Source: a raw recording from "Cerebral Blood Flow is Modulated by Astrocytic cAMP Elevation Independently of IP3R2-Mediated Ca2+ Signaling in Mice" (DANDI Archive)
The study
Astrocytes wrap the brain's blood vessels. The authors ask whether raising astrocyte cAMP with bPAC, a blue-light-driven enzyme, changes vessel diameter, and whether this needs calcium release through IP3R2.

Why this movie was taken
It is one of many recordings and belongs to the control group compared with bPAC mice; it was not chosen for what it shows. A female C57BL/6j mouse, 10 weeks old, under ketamine-xylazine, is filmed from above over somatosensory cortex with a one-photon macroscope. A red astrocyte calcium indicator brightens as calcium rises; vessels are dark and single cells are not resolved. Left: fluorescence, fixed contrast. Right: smoothed change from the first 14 s, from -20% (black) to +20% (white), mid-grey meaning none. Blue light is on from 14.2 to 17.2 s; the even flash then is light leaking into the camera. Blood volume, movement and bleaching also alter brightness, and neither motion nor bleaching was corrected. The clip covers 0 to 89.4 s, an excerpt (raw frames 255-704 of 1600), three raw frames averaged per frame, about 0.6 s apart, downsized. Scale not recorded; the view may be rotated or mirrored.

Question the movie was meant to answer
In a mouse without bPAC, does the astrocyte calcium signal or vessel appearance change around a 3 s blue-light pulse, and if so when and where?

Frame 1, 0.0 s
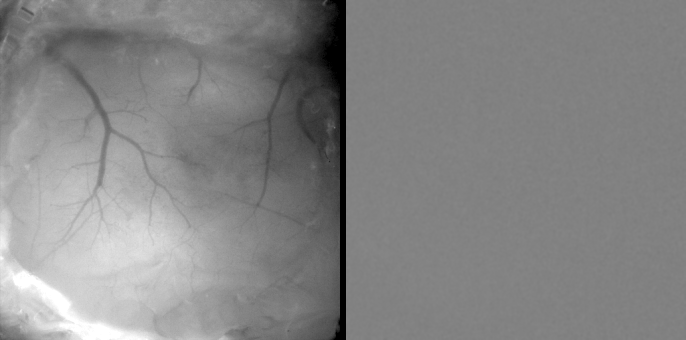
Astrocytes tile this patch of somatosensory cortex and wrap their endfeet around its vessels, where they sense neuromodulators and neuronal activity and can release substances that act on vascular smooth muscle and pericytes. Their calcium rises largely when IP3R2 opens stores in the endoplasmic reticulum, and in other work cAMP has been linked to both calcium signalling and vessel tone. The red indicator reports that calcium as a sum over many cells and their fine processes. Haemoglobin absorbs the light, so blood-filled surface vessels stand out dark: branching trunks taper into fine twigs and converge on a broad vessel at one edge of the window, probably a large vein or sinus, although arteries and veins cannot be told apart securely here.

This mouse has no bPAC, so blue light should not make cAMP. The pulse therefore tests what light itself, spontaneous astrocyte activity or drifting blood volume can do. Ketamine-xylazine should also damp noradrenergic drive, a strong trigger of cortex-wide astrocyte calcium.

At present the astrocyte network sits at its resting level: the change map is an even mid-grey, with no local calcium rise and no vessel outline that would betray a changing diameter or movement. This moment belongs to the baseline itself, so it shows stability, not absolute calcium.

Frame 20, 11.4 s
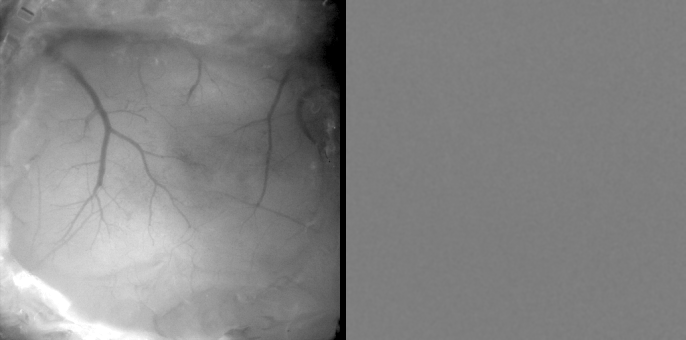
The astrocyte network stays at rest through nearly all of the pre-light period. No patch of cortex brightens, no calcium wave crosses the field, and neither the trunks nor their fine branches widen, narrow or shift enough to register here.

The field does dim slightly, and not quite evenly: the bright cortex around the left trunk's end branches loses about 0.8%, the rim about half that. Bleaching of the indicator is the likeliest cause, because the loss is greatest where the fluorescence is brightest and least over material that probably holds little indicator. A slow fall in lamp output could look similar, and a small fall in astrocyte calcium or rise in capillary blood volume cannot be excluded.

The quiet fits anaesthesia holding noradrenergic drive low, but small events in single processes or endfeet would be averaged away at this resolution. Because the loss already has this pattern before any blue light, a continued dimming of the same shape should not be credited to the pulse.

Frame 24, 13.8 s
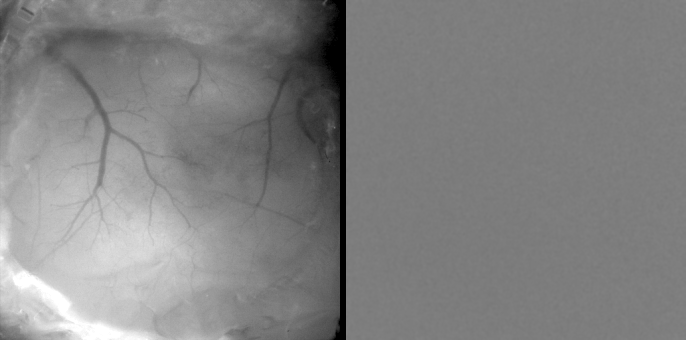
The astrocyte network reaches the end of its pre-light period without visibly changing. Over these last seconds no part of the cortex gains calcium signal and no vessel edge emerges in the change map beside either the large trunks or their fine branches. The slight dimming noted earlier, a little deeper in the bright cortex than at the rim, deepens by no more than about 0.2%, too little to separate bleaching from physiology.

Astrocyte calcium events typically last seconds or longer, so a cortex-wide event already under way would probably have shown by now. The pulse, due about 0.4 s from now, therefore meets tissue with no rise in progress and no resolvable drift in vessel outline. Because these frames are themselves part of the reference, a slow trend across the baseline would be partly hidden, and only the later frames can reveal it.

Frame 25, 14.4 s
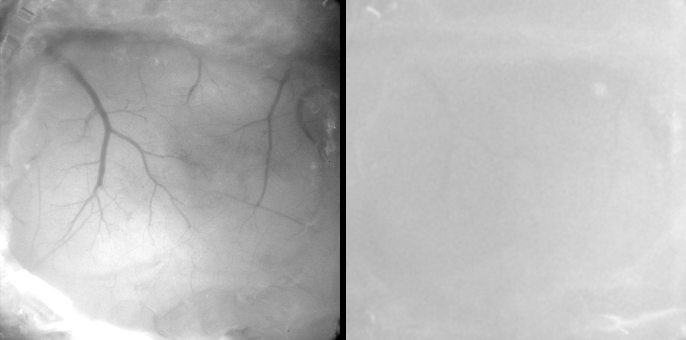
The blue pulse has just reached the cortex, and the astrocytes give no readable response to it yet. The signal jumps by roughly 12% across the whole field within one frame, including the tissue and material around the window's rim. Astrocyte calcium would not be expected to rise this abruptly everywhere, so this is the light leak, which hides any small calcium change while it lasts.

The jump is not perfectly even: the main trunks show as faint darker lines, and the rim brightens most. Haemoglobin absorbs blue light strongly, so blood probably returns less of the added light than the surrounding tissue does. Dilation could also darken vessels, but smooth muscle usually takes around a second or longer to change diameter visibly, and the trunks look no wider in the fluorescence view. These lines are therefore weak evidence for a vascular response. Without bPAC, no light-driven cAMP is expected; whether calcium or vessel outline changed can be judged only after the light goes off.

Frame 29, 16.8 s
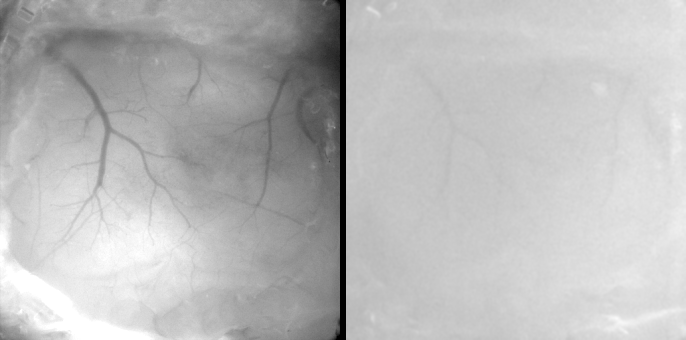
Within about 0.6 s of the light coming on, the cortex gains a further 1% or so above the leak, then levels off from 15.6 s. The rim gains only about 0.2%, and the rise is greatest in the bright tissue around the left trunk's end branches, so something in the indicator-bearing tissue is responding, not just the camera. A prompt rise that saturates while the light stays on fits blue light switching the indicator itself to a brighter state, which red indicators built on mApple do without any calcium change [PMC4846379]. Which indicator is used here is not stated, so a small astrocyte calcium rise remains possible.

The trunks stand out as dark lines throughout, about 0.4 to 0.6% below the tissue beside them at first and about 0.6 to 0.7% by 16.8 s in the largest. Haemoglobin absorbing blue light, with the brightening tissue around it, probably explains most of this; the last strengthening is only about twice the frame-to-frame scatter. Blue light alone can dilate arterioles under ketamine-xylazine, by about 24%, while veins stay unchanged [PMC5290324], but the left trunk's width stays within 1% and the right trunk's within about 2%. Dilation of that size is absent in these trunks, which may simply be veins.

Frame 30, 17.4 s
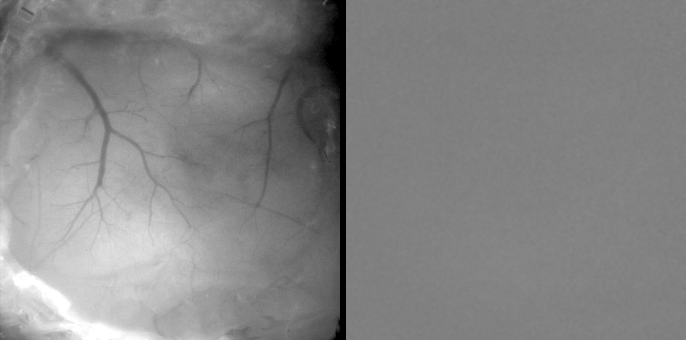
The cortex comes out of the blue pulse still slightly brighter than before it. As the light ends, the leak disappears within one frame and the rim returns to its pre-pulse level, but the bright tissue around the left trunk's end branches stays about 1% above where it stood at 13.8 s. This remnant has the same pattern as the extra gain during the pulse and not that of the leak, which was strongest at parts of the rim, so it is not leftover blue light.

It is probably the indicator relaxing from a blue-light-induced bright state: in R-GECO1, built on mApple, that state decays with a half-life of about 0.6 to 0.9 s with no need for calcium [PMC3586699]. A small astrocyte calcium rise would look the same in this one frame, and the indicator is not named, so its decay will matter.

The dark lines along the trunks almost vanish with the light. Smooth muscle would be unlikely to restore a dilated vessel in about 0.6 s, so blue light absorbed by blood remains the better reading, and the large vessels are essentially as they were. Delayed responses are not excluded, since vessels and astrocytes can both react seconds after a stimulus.

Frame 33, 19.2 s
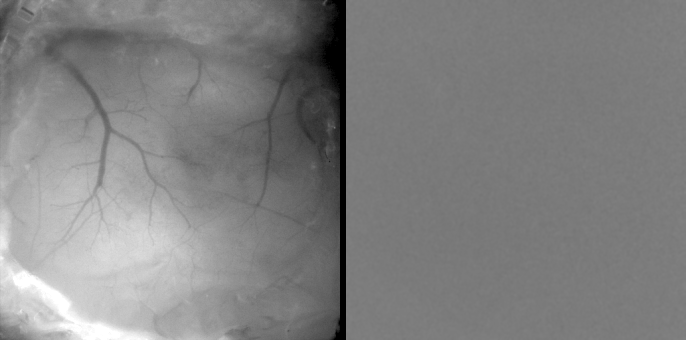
The cortex loses the brightness left over from the pulse, and its astrocytes show no delayed calcium rise. Around the left trunk's end branches the signal falls by nearly 1% between 17.4 and 18.0 s, while the rim falls by only about 0.2%, and by 18.6 s the cortex stands in the same relation to the rim as before the pulse. The fall is therefore patterned like the gain, and most of it is over within a second. That is as fast as an mApple-type indicator leaving its blue-light-induced bright state [PMC3586699], and quicker than most astrocyte calcium events, which last several seconds.

The further small dip at 19.2 s includes the rim, so it is more likely lamp output or another whole-field fluctuation than a response of the tissue. No patch brightens, no wave spreads, and the trunks and their branches neither widen visibly nor leave a clear outline in the map. A delayed rise in capillary blood volume is not needed to explain this dimming, although one of a few tenths of a per cent could be hidden in it.

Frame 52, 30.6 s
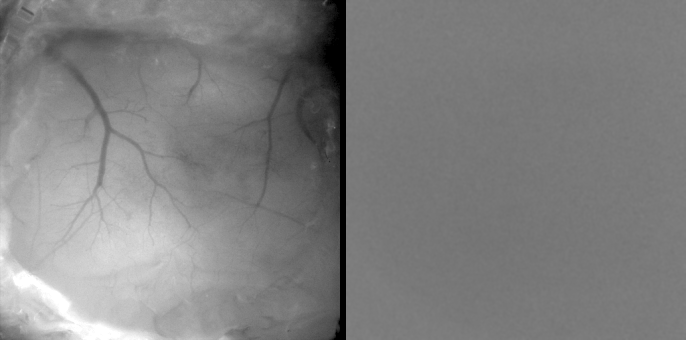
The astrocyte network shows no delayed calcium rise in the 13 s after the pulse. No patch of cortex brightens, no wave spreads, and the trunks and their branches keep their width, leaving no clear outline in the change map.

The tissue signal resumes its slow decline, by about 0.5 to 0.7% over these 11 s in the bright cortex and by 0.2% or so at the rim. The central cortex is thus a little darker than the margins of the window, continuing the uneven loss seen before the pulse. Bleaching probably explains it, if indicator and excitation light contribute most there; slightly more blood in the unresolved capillaries or a small calcium decline could look similar. Brief ups and downs, such as near 27 and 28.8 s, appear at the rim too, so lamp output or some other whole-field fluctuation is a likelier source than local physiology.

Beyond the short-lived brightening tied to the light, blue light without bPAC has caused no resolvable astrocyte or large-vessel response, though small vessel changes could be missed.

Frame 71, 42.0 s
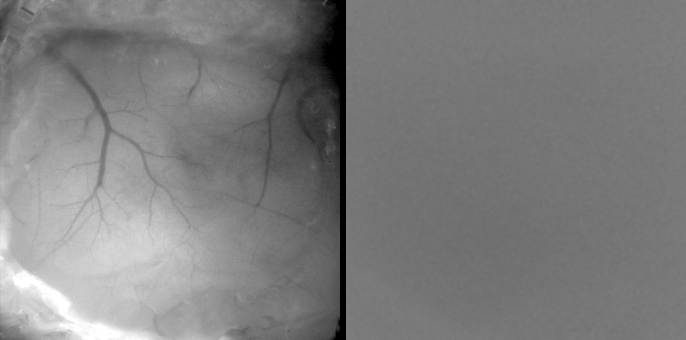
The astrocyte network still mounts no delayed calcium rise, now nearly 25 s after the pulse. No patch brightens or spreads, and the left trunk's width stays within about 1%, so the large vessels neither widen nor narrow resolvably.

The cortex keeps losing a little signal, roughly another 0.5 to 0.7%, with the deepest loss in the bright tissue around and below the left trunk's branches and much less near the rim. In averaged views the left trunk has itself lost about 0.1% less than the tissue beside it. Bleaching probably explains both, since a dark vessel and the rim contribute less indicator light that can be lost; a slow change in lamp output could add to it.

The slight recovery around 34 s, of about 0.3%, occurs at the rim as well as in the cortex. A shared swing points to the lamp or another whole-field cause more than to astrocyte calcium or capillary blood volume, though light scattered from the cortex could carry some of it. The slow, broad course gives no reason to credit the blue light.

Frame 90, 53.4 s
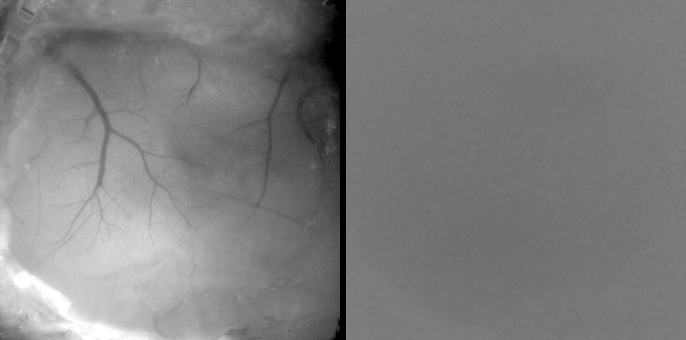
The astrocyte network stays at rest more than 36 s after the pulse. No patch of cortex gains calcium signal, no wave spreads, and the left trunk's width changes by less than about 1%. Averaged over these seconds, the left trunk appears about 0.15% lighter than the tissue around it, too little to see reliably in one frame; it has simply lost slightly less of its signal.

The slow loss pauses until about 48 s and then resumes, so that by 51 to 53 s the bright cortex is roughly 0.4% lower than at the start of this stretch. The pause and the brief upturns within it appear at the rim too. They therefore probably reflect lamp output or another whole-field fluctuation laid over continuous bleaching, and give little support to a swing in capillary blood volume or astrocyte calcium. The cortex below the left trunk's branches remains darker than the rim. None of this has a fixed relation to the pulse, so it reads as background, not a late response to light.

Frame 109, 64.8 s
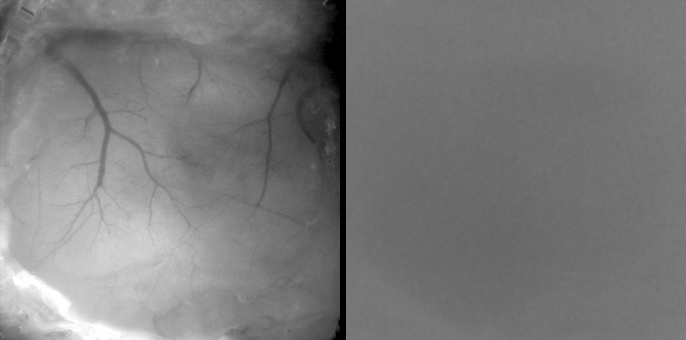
The cortex continues its slow loss of signal, while the astrocytes show no calcium rise up to about 48 s after the pulse. The bright tissue around and below the left trunk's branches falls by roughly another 0.8 to 1%, and the rim by about half as much, so the same pattern is deepening and no new event is spreading. That favours bleaching, with any lamp drift added to it.

Small reversals, such as the brief upturn at 61.2 s and the dips at 63.0 and 64.8 s, last one or two frames and occur at the rim together with the cortex. A whole-field source such as the lamp is therefore likelier than astrocyte calcium or local blood volume.

The left trunk still shows as very slightly lighter than its surroundings in averaged views, by about 0.1 to 0.15%, no more than before, and its width holds within about 1%. A resolvable change in large-vessel diameter is unlikely to be driving the loss. Nothing in the timing points to the blue light.

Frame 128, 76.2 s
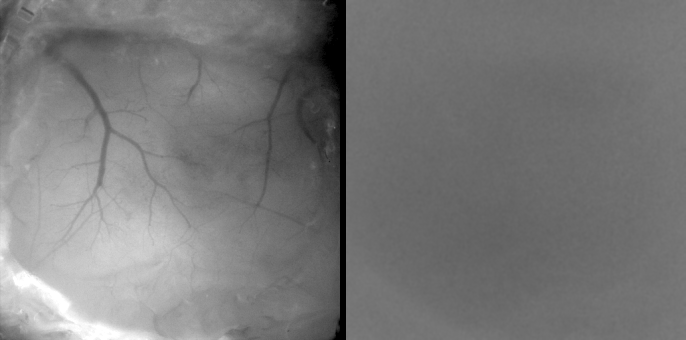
The astrocyte network remains at rest about 59 s after the pulse, while the cortex continues its slow loss of signal. No patch gains calcium signal and no wave spreads. The left trunk's width holds within about 1%, and it stays lighter than the adjoining tissue by less than 0.2%, visible only when frames are averaged.

The further loss is about 0.5% in the bright tissue around and below the left trunk's branches, small but larger than the scatter between frames, and about the same at the rim over these seconds. A second, fainter low in the bright tissue between the small branch near the broad vessel and the right trunk is now easier to see. Both lows lie in bright tissue, while the rim has lost least overall. That pattern fits bleaching, probably because indicator or excitation light makes up more of the signal there; the share in which the rim takes part could include a fall in lamp output. A small rise in capillary blood volume or fall in astrocyte calcium could look similar. The gradual course still gives no reason to credit the blue light.

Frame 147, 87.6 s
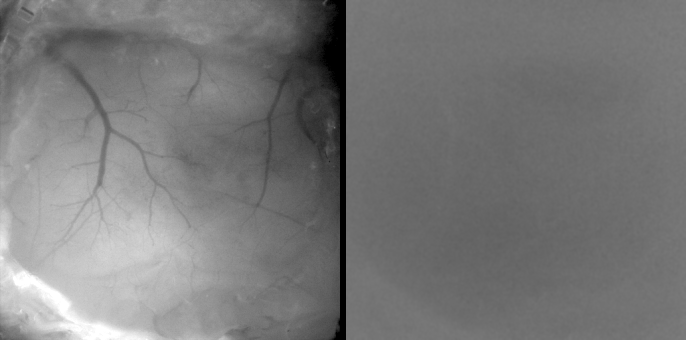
The astrocyte network still shows no calcium rise 70 s after the pulse, and the left trunk becomes just visible as a faint lighter line around its fork in single views of the change map, for example at 79.8 and 87.6 s. This is not a new event: the trunk's lead over the tissue beside it has grown gradually, from about 0.1% some 40 s earlier to about 0.2 to 0.25% now, keeping rough step with the tissue's own loss.

Slow growth in proportion to the loss fits uneven bleaching, with less of the light over the blood-filled trunk coming from indicator that can bleach. Slight narrowing would also lighten it, but the trunk's width has changed by less than 1%, and the brain has hardly moved, so neither is needed.

The tissue dips to its lowest level around 86.4 s and recovers by roughly 0.8% at 87.6 s. The rim recovers too, by about 0.6%, so this is probably a whole-field fluctuation such as the lamp, not a calcium rise. The low between the small branch and right trunk becomes clearer. These late, weak changes give no reason to credit the blue light.

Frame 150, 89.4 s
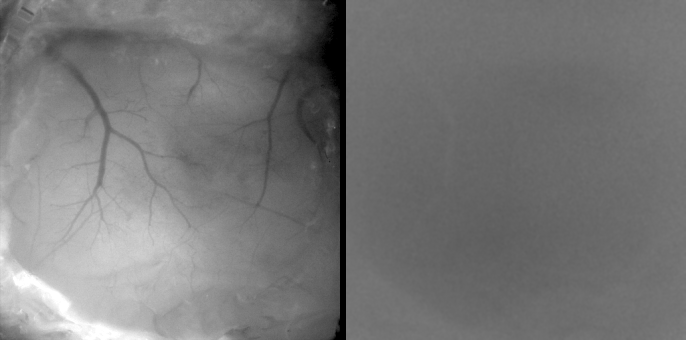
The astrocyte network reaches the end of the clip without a calcium rise, 72 s after the pulse. No patch brightens or spreads. Over these last two seconds the cortex slips back from its high at 87.6 s by roughly 0.5%, and the rim slips with it by nearly as much, as expected of a whole-field fluctuation over slow bleaching.

The left trunk's faint lighter line looks weaker at 88.2 to 88.8 s and clearer at 89.4 s, but the trunk's lead over nearby tissue never disappears and only varies within its usual scatter. Noise over a small, lasting difference in bleaching explains this better than a vessel repeatedly changing calibre within a second. The trunk's width still does not change resolvably.

Overall, this mouse without bPAC shows no sustained astrocyte response and no resolvable large-vessel response to blue light. What it shows is the leak during the pulse, a brightening of about 1% in the indicator-bearing cortex that fades within about a second of the light ending and is probably the indicator's own reaction to blue light, and a slow, mostly bleaching-like loss. One recording cannot exclude small endfoot calcium events or diameter changes.

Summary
Astrocytes wrap the cortical vessels with endfeet, and their calcium, released largely through IP3R2, may influence vascular tone. Without bPAC, blue light should not raise their cAMP. From 0 to 13.8 s the network rested: no patch gained calcium signal and no vessel changed outline, while the bright cortex dimmed by under 1% and the rim by about half that. At 14.4 s the whole field jumped by roughly 12%, including the non-neural rim, which is light leak. Within 0.6 s the indicator-bearing cortex gained about 1% more, which the rim did not share. That gain outlasted the leak at 17.4 s and was gone by about 18.6 s. It is probably the indicator switching to a brighter state in blue light, as mApple-based red indicators do without calcium [PMC3586699, PMC4846379]. The trunks appeared as faint dark lines during the pulse and almost vanished with it, so blue absorption by haemoglobin explains them better than dilation. Afterwards no calcium wave or local rise appeared. The tissue lost signal slowly and unevenly, ending roughly 4.5% below baseline where the loss was deepest and about 2% below at the rim. Brief reversals were shared by the rim. Bleaching probably dominates. The left trunk lost slightly less than its surroundings, a difference that grew gradually to about 0.25% without resolvable narrowing.

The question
In this mouse, large-vessel appearance did not change resolvably, and the astrocyte signal changed only by a short-lived gain of about 1% locked to the light (from about 15.0 s, gone by 18.6 s), greatest around the left trunk's end branches. Two other control mice given the same pulse show a similar remnant, so it does not need bPAC. The slow loss was under way before the pulse, and the same mouse given a 200 ms pulse shows it too, so it is not a response. By contrast, one bPAC mouse brightened by about 55% within 3 s of a 200 ms pulse, so a response of that kind would have been obvious. The movie answers partly: it argues against a large or lasting response, but leak and the indicator's own light reaction hide small calcium changes during the pulse, bleaching could mask a slow change of about 1%, and endfoot events or small diameter changes are unresolved. One animal cannot speak for the group.

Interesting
1. The astrocytes showed no resolvable spontaneous calcium event for 89 s. Noradrenaline is a main driver of astrocyte calcium and anaesthesia severely attenuates it [PMC9352348], but weak indicator expression could look the same. I am confident of the absence at this scale, not of its cause. Test: film the same mouse awake, with a startle or locomotion as positive control, and use two-photon imaging for single endfeet.

2. The cortex gained about 1% in blue light and lost it within about a second. Indicator photoswitching fits the speed, the pattern and its presence in other controls; a brief calcium rise is the alternative. Confidence is moderate, because the indicator is not named. Test: repeat with a red indicator that does not photoswitch, such as jRCaMP1a [PMC4846379], or with calcium release blocked, and vary blue-light power.

3. Blue light alone dilates arterioles by about 24% under ketamine-xylazine, sparing veins [PMC5290324], yet these trunks kept their width within about 2% during the pulse. They may be veins, or the light may have been too weak at the tissue. I am confident of the absence of a large dilation in the trunks, not of the reason. Test: identify arterioles with a plasma dye and flow direction, then measure their diameter at full resolution while varying blue-light power.

